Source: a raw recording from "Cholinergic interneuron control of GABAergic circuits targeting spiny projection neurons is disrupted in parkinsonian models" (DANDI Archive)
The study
The authors ask how striatal cholinergic interneurons influence GABAergic circuits that target spiny projection neurons, in healthy mice and Parkinson's disease models. One part images electrically evoked acetylcholine release in 280 µm sagittal brain slices.

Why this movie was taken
It is one of many repeated trials in control and model mice, not chosen for what it shows. This is a control male C57BL/6 mouse (mouse 3, slice 1, field 3, trial 1). Two-photon imaging (920 nm) of GRAB-ACh3.0, a membrane sensor that brightens when it binds extracellular acetylcholine. Left: fluorescence, fixed linear contrast. Right: dF/F against the 3 s before the pulse, black -20%, white +150%. One electrical pulse is logged at 4.95 s, from a bipolar electrode outside the field. The clip runs 0 to 9.042 s, 177 frames, about 0.05 s apart. The disc is 50 µm across (0.13 µm per displayed pixel); black corners and central dot are unscanned. Fine flicker is photon noise. Three-frame smoothing blurs timing slightly, and spatial smoothing, stronger on the right, hides fine detail. No motion or bleaching correction. No structures are labelled; any drug treatment is not given here.

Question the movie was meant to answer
Does the acetylcholine signal in this field change around a single electrical pulse, and if so when, where and for how long?

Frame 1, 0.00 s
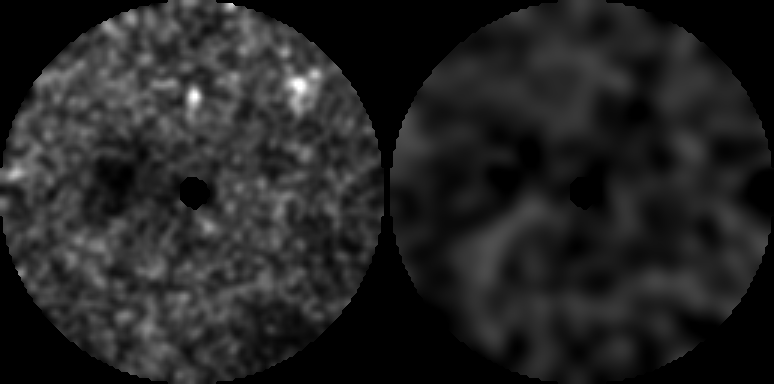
The striatal neuropil is at rest, about five seconds before the pulse, with no acetylcholine event apparent. This tissue is a dense felt of dendrites, axons and glia, and cholinergic interneurons, though only 1-2% of striatal neurons, fill it with highly branched axons. In slices many of these cells fire spontaneously, so some background acetylcholine is expected, while acetylcholinesterase breaks it down quickly. GRAB-ACh3.0, a muscarinic-receptor-based sensor on cell membranes, brightens when acetylcholine binds from outside; it reports transmitter reaching the membrane, not spikes or vesicle fusion directly.

Sensor-bearing membranes give a dim, finely grained signal across the 50 µm field. Two darker patches, one beside the unscanned centre and one near the lower edge, are probably cell bodies or other structures that exclude the sensor; a few bright spots may be dense membrane or autofluorescent material. The dF/F map stays near baseline, and its faint mottling is what photon noise would produce in a single frame. Because dF/F is relative, it cannot reveal how much acetylcholine is already present.

The pulse should depolarise cholinergic axons, directly or through other stimulated fibres, and test whether they release enough acetylcholine to be sensed here, and how fast it is cleared.

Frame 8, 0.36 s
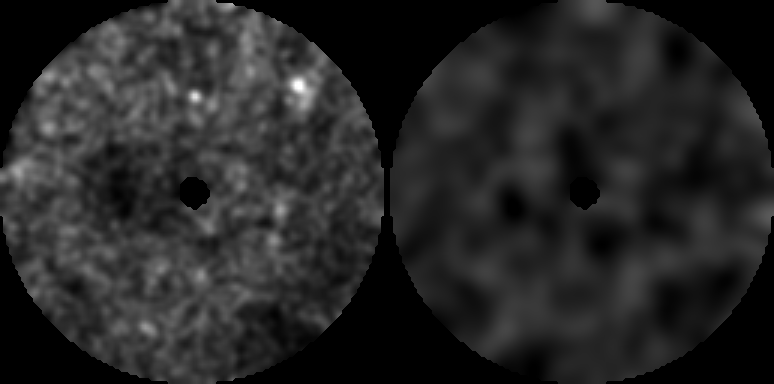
The cholinergic axons here produce no acetylcholine event that rises above the noise: the sensor signal stays near baseline across the field, still more than four seconds before the pulse. The faint dF/F patches reshuffle within a few frames, and those that linger, such as a dim spot beside the centre, last about as long as the smoothing would make them. A real transient should outlast that, because GRAB-ACh3.0 is known to lose its signal over hundreds of milliseconds or more after binding acetylcholine.

This quiet does not show that the interneurons are silent. If several cells fire out of step, their overlapping axons would probably supply a fairly steady low level of acetylcholine, which the relative baseline would absorb; small, local release could also be lost in the noise.

The two sensor-poor patches and the brightest spots hold their places, which supports reading them as real structures in a stable focal plane.

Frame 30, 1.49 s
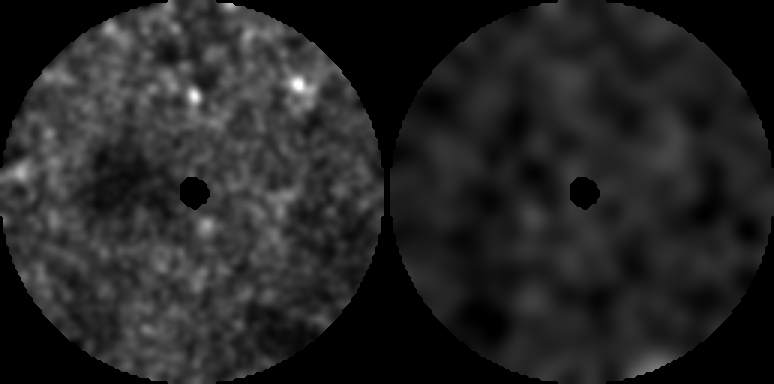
The cholinergic axons still produce no acetylcholine transient that the sensor can resolve, so the striatum remains in its unstimulated steady state. Known firing rates in slices are around one to several spikes per second, so any active interneuron with axon here would probably have fired during this 1.1 s. Either those spikes were scattered among overlapping axons, each adding too little acetylcholine to stand out, or few local axons were active; this signal cannot separate the two. Brief dF/F patches beside the unscanned centre appear on different sides and do not persist or spread, as noise would.

The dF/F baseline is taken from 1.95 s onward, and these earlier frames lie slightly above it: the field mean sinks from about 3% above baseline in the first second to roughly 1.5% by now. So gentle a slide is probably slight bleaching or optical drift, though a slow fall in resting acetylcholine would look the same; nothing suggests a large change in either. The persistent sensor-poor patch beside the centre is roughly 10 µm across, which would fit a spiny projection neuron's cell body, though it is unlabelled.

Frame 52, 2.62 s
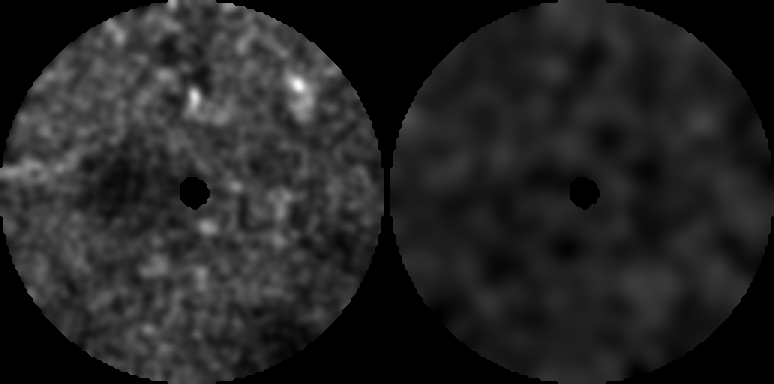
The resting striatum stays in steady state: the cholinergic axons release no burst of acetylcholine that lifts the sensor signal above its flicker, with more than two seconds left before the pulse. No dF/F patch grows, spreads or outlasts its neighbours. From 1.95 s the frames belong to the baseline itself, so their average near zero is built in; more telling is that no step appears as the recording enters that window, and that no field-wide rise or dip occurs within it. A synchronous burst or pause among local interneurons, if large enough, should have produced one.

A thin sensor-bearing process is now easier to make out, running in from the edge toward the large sensor-poor patch. It is probably a neurite or glial process. Its visible length varies from frame to frame without a lasting dF/F change, so noise or slight focus shifts explain this better than acetylcholine binding or growth.

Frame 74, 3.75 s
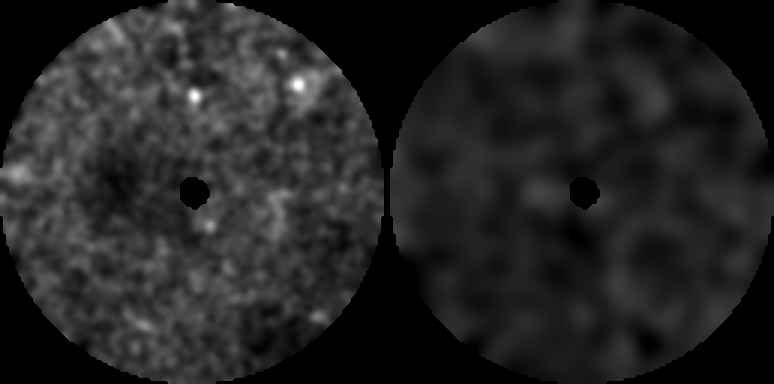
The striatal neuropil does not visibly change: acetylcholine stays at its resting balance of release and breakdown, with no resolvable transient and 1.2 s left before the pulse. The clearest dF/F patch, near the edge at 3.54 s, has gone by 3.75 s and lies where sensor signal is low, so photon noise is magnified when divided by a small baseline. It fades faster than GRAB-ACh3.0 would be expected to after a real release event.

The thin process no longer reads as a continuous line, leaving mainly a bright point at the edge, while the large sensor-poor patch and the two brightest spots stay put. This fits a faint structure near the detection limit better than growth or retraction.

The quiet matters for what follows. In other striatal slice work, M2/M4 autoreceptors on cholinergic axons curb further release after acetylcholine builds up; no visible surge here would have newly engaged that brake, although tonic acetylcholine may already do so.

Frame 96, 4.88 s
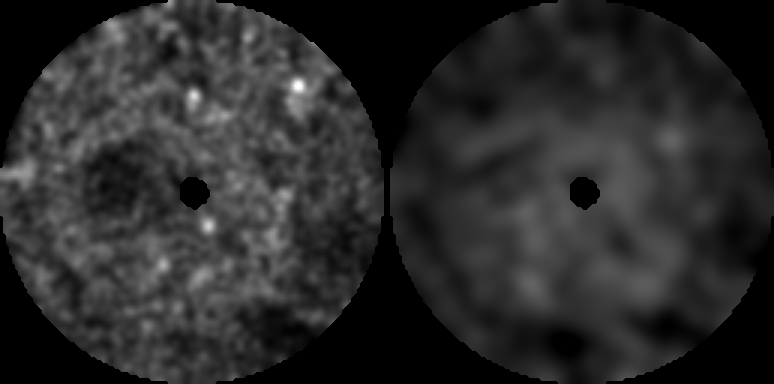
The striatal neuropil has probably just begun its evoked acetylcholine response. After staying quiet to at least 4.68 s, the sensor signal rises across a broad central area at 4.88 s, well above the earlier flicker. Acetylcholine is probably binding GRAB-ACh3.0 on many membranes at once, as expected if the pulse recruits many overlapping cholinergic axons, directly or through other fibres. The sensor-poor patch stands out more sharply as nearby neuropil brightens, which fits a cell body surrounded by responding membrane.

The apparent lead of about 0.07 s over the logged pulse need not mean spontaneous release, because three-frame smoothing can draw in signal from the next frame, during which the pulse falls. The weaker rim is not evidence that release starts centrally: if the disc is scanned in a spiral, rim and centre are sampled at different moments around the pulse. A brief stimulation artefact is also possible; a signal that persists and decays slowly would favour acetylcholine.

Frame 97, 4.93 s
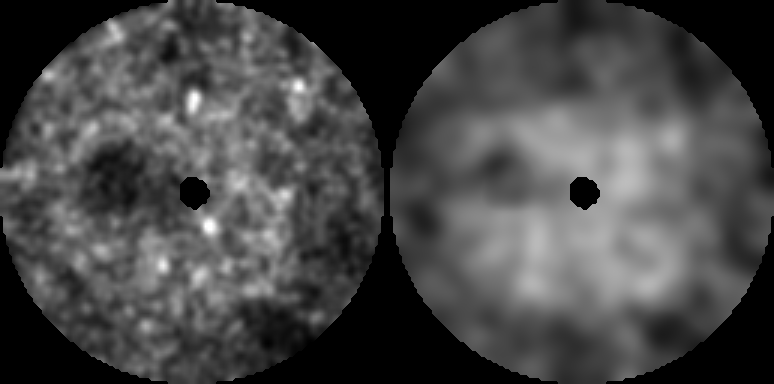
Acetylcholine is now flooding the neuropil: across the central field GRAB-ACh3.0 climbs from roughly 30% above baseline at 4.88 s to about 80% here, with the rim lagging. Many membranes brighten together rather than one spot spreading outward, so the likely source is near-synchronous release from many varicosities of overlapping cholinergic axons, with diffusion blending their output. Release takes milliseconds, whereas this sensor is known to take tens of milliseconds or more to reach its full signal, so the climb partly reflects binding.

The sensor-poor patch beside the centre rises much less than the neuropil around it. That supports a cell body and weakens the artefact explanation, since stray light would add equally everywhere and produce a larger dF/F where baseline is low.

The centre-to-rim gradient may still be scan timing: with smoothing, regions sampled later in the pulse frame would contain more post-pulse signal. If so, the rim should soon catch up.

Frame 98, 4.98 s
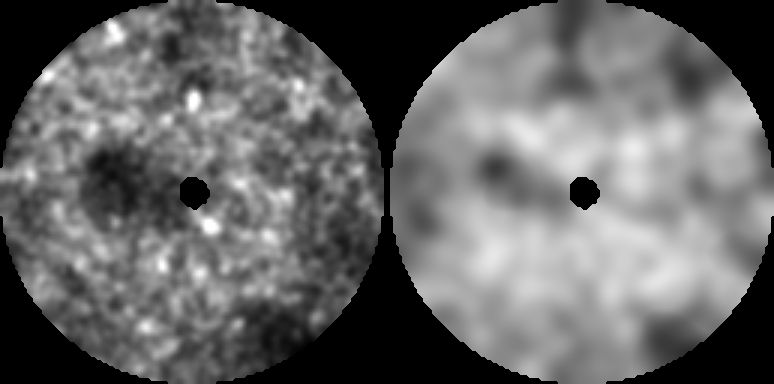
Acetylcholine signal now covers nearly the whole field. GRAB-ACh3.0 in the outer neuropil climbs from roughly 25% to about 70% above baseline, while the central neuropil goes from about 75% to just over 100%. The rim's catching up supports scan timing as the main cause of the earlier gradient, although slightly later or weaker release there remains possible. Such a field-wide rise fits axons recruited almost together better than transmitter diffusing from one site.

The central rise is smaller than in the preceding frame, so binding may be nearing its peak. Release itself has probably largely ended, with the sensor still reporting acetylcholine that cholinesterase is starting to remove.

The sensor-poor patches beside the centre and near the lower edge lag behind. Their residual fluorescence probably includes autofluorescence or internal sensor that extracellular acetylcholine cannot reach. Elsewhere, the patchiness may reflect uneven sensor, background or noise as much as release hotspots.

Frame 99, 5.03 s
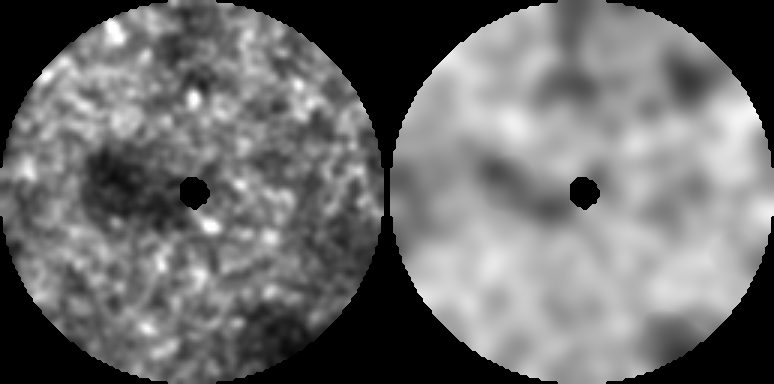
The acetylcholine response has reached its field-wide peak, with binding to GRAB-ACh3.0 about balanced by transmitter loss and unbinding, but the two parts of the field are not at the same point. The outer neuropil rises again, from about 70% to nearly 90% above baseline, while the central neuropil slips from just over 100% to about 94%. That central slip is larger than the field's resting flicker, so loss of bound transmitter is probably beginning there. With centre and rim now nearly level, scan timing becomes the stronger explanation for the early gradient.

The smoothing should no longer reach back to the pulse frame, so this sustained signal argues against a brief stimulation artefact and for bound acetylcholine. Vesicle release need not be continuing, because the sensor outlasts it.

The sensor-poor patch beside the centre still responds weakly, as do the one near the lower edge and smaller areas near the upper edge. One of those upper areas lies over the brightest fixed spot, which barely brightens; its light is therefore probably autofluorescence or sensor that acetylcholine cannot reach. The others fit cell bodies or processes with little accessible sensor, whereas the shifting bright patches do not establish release hotspots.

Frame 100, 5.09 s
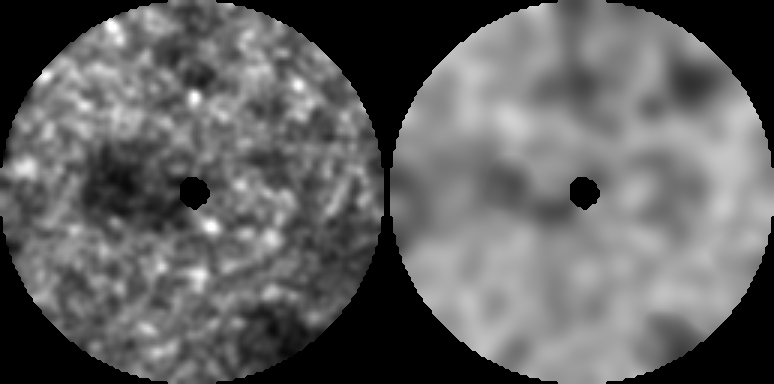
Clearance of acetylcholine now outweighs release, so the evoked response has passed its peak. In the central neuropil GRAB-ACh3.0 falls from about 94% to roughly 77% above baseline, and the lower neuropil from about 103% to 85%, too broadly for local flicker. The outer neuropil peaked about a frame later and has fallen less, from nearly 90% to about 75%, which again fits scan timing.

Acetylcholinesterase is probably destroying free acetylcholine, with diffusion helping, while the sensor lags because bound transmitter must first leave it. The fall therefore need not match the true clearance rate. It also gives no sign of a second, field-wide release strong enough to sustain the peak; autoreceptor braking could contribute, but this signal cannot show it.

The sensor-poor patches remain weakly responsive, and surrounding neuropil loses signal without the decline spreading from one place, as expected of clearance throughout the tissue.

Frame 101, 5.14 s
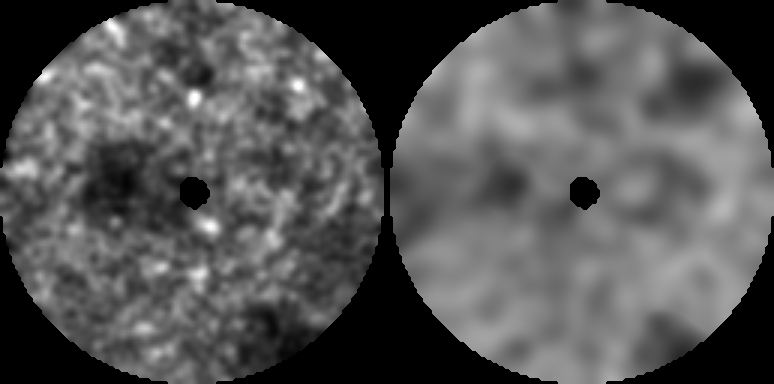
Acetylcholine clearance continues through the neuropil, and GRAB-ACh3.0 is losing its bound transmitter at a steady, rapid pace. In the central neuropil the sensor falls from about 77% to roughly 60% above baseline, and in the lower neuropil to a little under 70%, a second consecutive broad drop, so this is a true decay and not flicker. The outer neuropil falls too and is now level with the centre. The cell-sized patch beside the centre keeps its place and outline, which argues against a focus shift as the cause.

About 0.15 s after the central peak, some 40% of the response there has gone. In other striatal slices, blocking acetylcholinesterase prolongs evoked GRAB-ACh3.0 signals (PMC10579353, PMC13449880), so the enzyme probably has free transmitter already low here, and sensor unbinding may now set much of this pace.

No patch rebounds or holds its peak, so there is no sign of renewed, synchronous release by the cholinergic axons.

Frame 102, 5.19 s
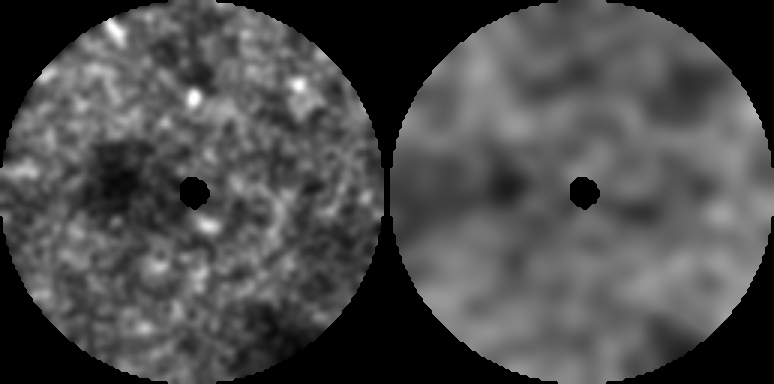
Acetylcholine clearance continues, and GRAB-ACh3.0 keeps releasing bound transmitter with no sign of a pause. In the central and outer neuropil the sensor drops from about 60% to just under 50% above baseline, while the lower neuropil remains nearer 55%. Successive central values of about 94, 77, 61 and 49% mean that roughly a fifth of the signal is lost per frame. That fits first-order decay with a time constant a little over 0.2 s, although so few smoothed points cannot exclude a straight-line fall.

Such a course would be expected if acetylcholinesterase has largely ended new binding and the remaining occupied sensors unbind independently. Some lingering or low-level release could still be hidden within it.

A new weak patch on the opposite side of the unscanned centre from the putative cell body falls much further. Its shape changed within one frame, so noise is likelier than locally faster breakdown.

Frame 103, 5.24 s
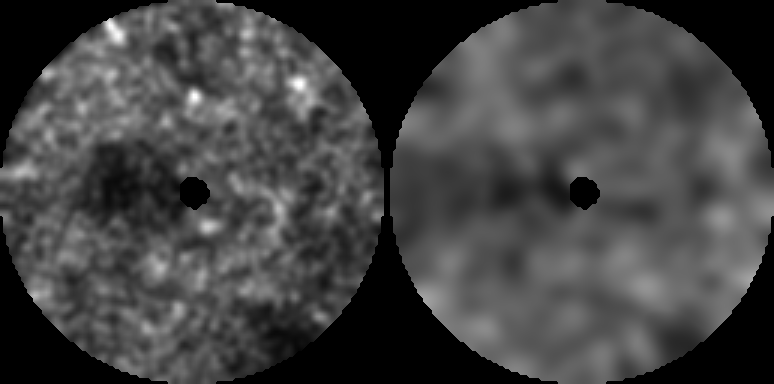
Clearance of acetylcholine goes on, but GRAB-ACh3.0 now loses less signal per frame because fewer sensors still hold transmitter. The central neuropil falls from just under 50% to just under 40% above baseline, a drop of about 10 points after earlier drops near 17, 16 and 12. Shrinking steps favour the first-order decay proposed in the previous note over a straight-line fall, and suit occupied sensors unbinding independently while acetylcholinesterase keeps free acetylcholine low. The outer neuropil is level with the centre, so the timing difference that separated them during the rise has almost vanished.

The weak patch opposite the putative cell body is still low. Its resting signal is ordinary for this neuropil and it responded fully at the peak, so it is not a sensor-poor structure; a dip spread between neighbouring frames by the smoothing remains the likelier reading. A new patch between that cell body and the unscanned centre drops to about baseline, too abruptly to be convincing as local clearance. The cholinergic axons show no renewed, synchronous release.

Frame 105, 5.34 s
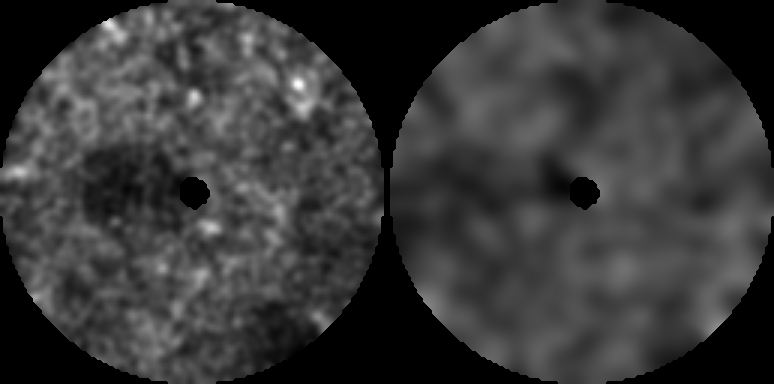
Acetylcholine's evoked signal keeps fading, as GRAB-ACh3.0 gives up bound transmitter faster than any remaining acetylcholine reoccupies it. Over 0.1 s the field mean falls from just under 40% to roughly 26% above baseline, in steps of about 8 and then 6 points per frame after the earlier 10. Centre and rim decline together and stay within a few percent of each other, as expected when two slightly offset decays approach baseline. A time constant a little over 0.2 s predicts about 24-25%, so the course still fits; a small slower tail, from lingering acetylcholine or slow unbinding, cannot yet be excluded.

The weak patch just across the centre from the putative cell body blends into the neuropil again, as noise would. The near-baseline patch beside that cell body is deepest at 5.29 s; since smoothing spreads that one frame across all three, its persistence does not establish faster local clearance. No renewed synchronous release appears.

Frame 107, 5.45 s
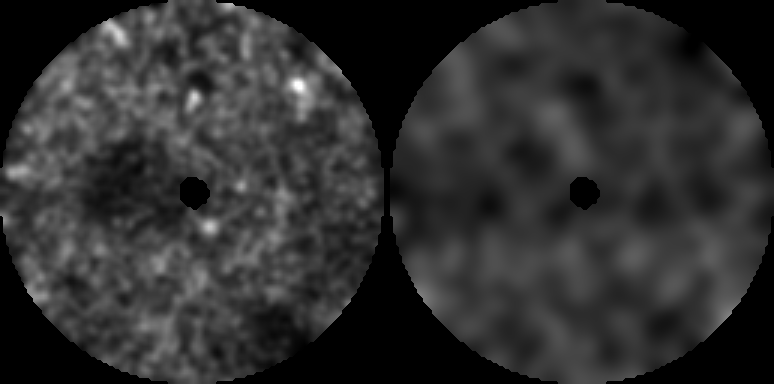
GRAB-ACh3.0 has now shed most of the acetylcholine bound after the pulse, and the neuropil is approaching its resting balance. Over 0.1 s the central neuropil falls from about 25-30% to roughly 15% above baseline, while parts of the lower and outer neuropil stay nearer 20-25%. The 0.2 s time constant predicts about the same fall, so no slow tail from lingering acetylcholine is needed yet, though a small one could hide in flicker that is now nearly as large as the signal.

The putative cell body blends more into its surroundings, as expected when responding membrane around it dims while its own signal changes little.

The near-baseline patch between that cell body and the unscanned centre has largely filled in as the field dimmed, which supports noise over locally faster breakdown. Other weak patches appear elsewhere, equally unconvincing. The cholinergic axons produce no visible second release, but smaller, unsynchronised release may have resumed undetected.

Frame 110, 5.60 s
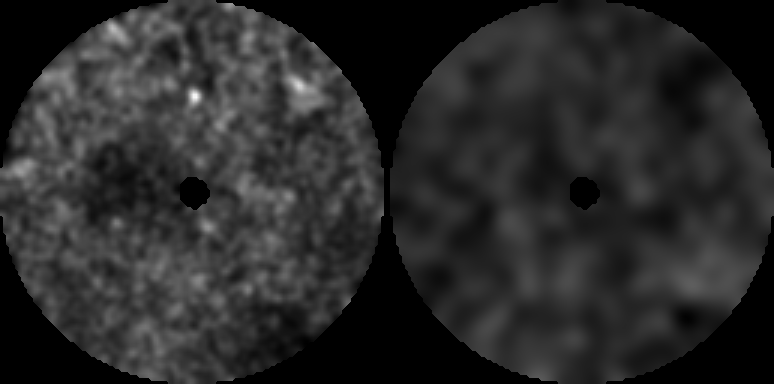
GRAB-ACh3.0 is now close to its resting occupancy, about 0.65 s after the pulse, as the last of the evoked acetylcholine signal leaves the neuropil. Over 0.15 s the central neuropil falls from about 15% to roughly 5-10% above baseline, near the 7-8% that a time constant a little over 0.2 s predicts. Acetylcholinesterase has therefore probably kept free transmitter too low to reoccupy many sensors, and no field-wide slow tail is needed, although one of a few percent would be hidden by flicker.

One stretch of outer neuropil, on the far side of the centre from the putative cell body and above the lower sensor-poor patch, stays nearer 25-30%, where it has hovered since about 5.3 s. It is visible in frames too far apart to share smoothed data, so it is less easily dismissed than earlier patches. Lingering acetylcholine or asynchronous release could sustain it, but the sensor is dim there, which magnifies noise; it should be watched. Elsewhere the cholinergic axons show no resurgence.

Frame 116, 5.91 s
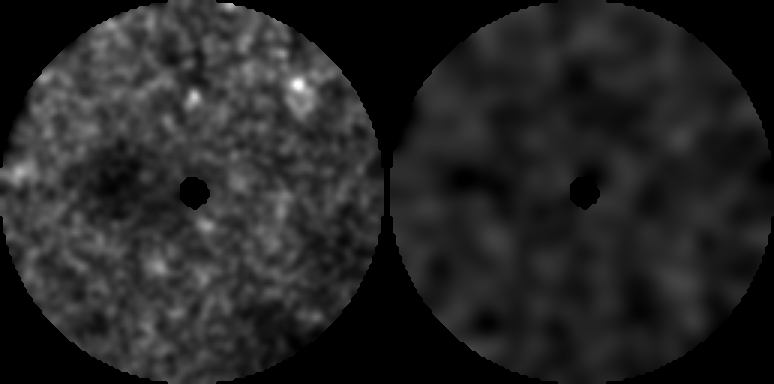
The striatal neuropil has returned to about its resting acetylcholine balance, within roughly a second of the pulse. GRAB-ACh3.0 loses its last field-wide excess, from about 5-10% above baseline to about 2%, where the decay would place it and where flicker sets the limit.

The outer stretch that had lagged holds above 20% until about 5.65 s, breaks into streaks by 5.70-5.75 s, and is mostly near baseline by 5.81 s. Sustained local release is therefore unlikely. Slightly slower clearance there is possible, but noise over dim sensor could explain it too. A patch farther along the rim, brightest around 5.70-5.75 s, fades about as fast as smoothing would allow.

The signal shows no clear field-wide undershoot. In other work, cholinergic interneurons often pause after strong activation, and autoreceptors curb release; either could be happening here, but resting acetylcholine may be too low for its loss to show.

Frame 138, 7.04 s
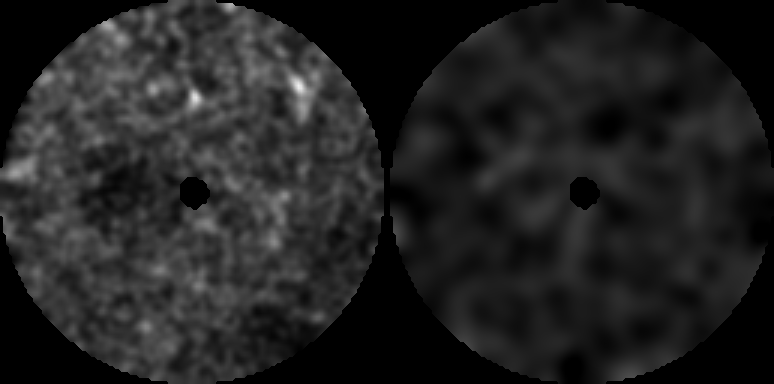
The striatal neuropil stays at its resting acetylcholine balance through two seconds after the pulse, with no resolvable second release. GRAB-ACh3.0 flickers within several percent of baseline across the field. Its brightest patch, below the putative cell body at 6.27 s, is gone by 6.47 s, and the later faint streaks beside the unscanned centre do not persist either, so none is a convincing release site.

In other work, cholinergic interneurons can fire a rebound after a pause. A synchronous rebound strong enough to lift the field by even 3% does not appear here, though scattered firing would be hidden, as it was before the pulse.

The field mean slips from about 2% above baseline at 5.91 s to about 2% below it by 6.68-7.04 s. The first part is probably the last sensor unbinding. The rest continues a slow decline that was already under way before the pulse, and the brightest fixed spot, which did not brighten with the response, fades too. Slight bleaching or optical drift therefore explains it better than a fall in tonic release. The putative cell body and bright spots keep their places, so a large focus shift is unlikely to be masking a change.

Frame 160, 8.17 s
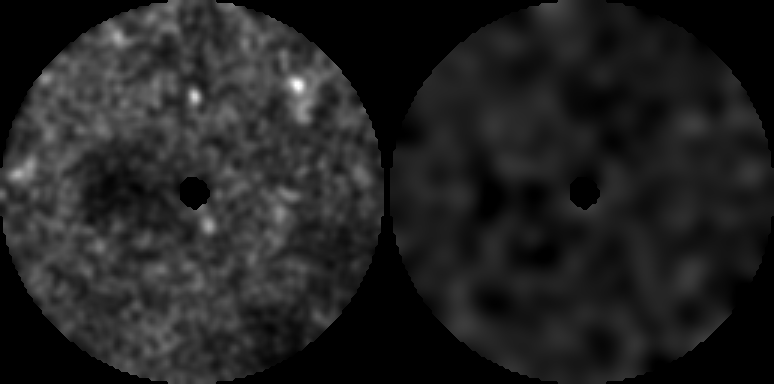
The striatal neuropil holds its resting acetylcholine balance to more than three seconds after the pulse, and the cholinergic axons produce no second event the sensor can resolve. Brief dF/F patches, such as one at the lower rim at 7.40 s and one below the putative cell body at 7.96 s, are each gone by the next view about 0.2 s later. Small dips cluster around that cell body at 8.17 s, where the sensor is sparse and noise is magnified.

The field stays about 2% below baseline without clear recovery. Sensor unbinding should have finished well before this. Cue-evoked pauses last a few hundred milliseconds to about a second in animals (PMC8878708), although interneurons can fall silent for longer after a burst (PMC6587740). The level is falling ever more slowly along a decline that began before the pulse, making slight bleaching or drift likelier; reduced tonic release remains possible.

A small bright spot just below the unscanned centre recurs in place without a new dF/F rise. It had brightened with the neuropil during the evoked response, so it is probably a fixed, sensor-rich piece of membrane and not an independent release site.

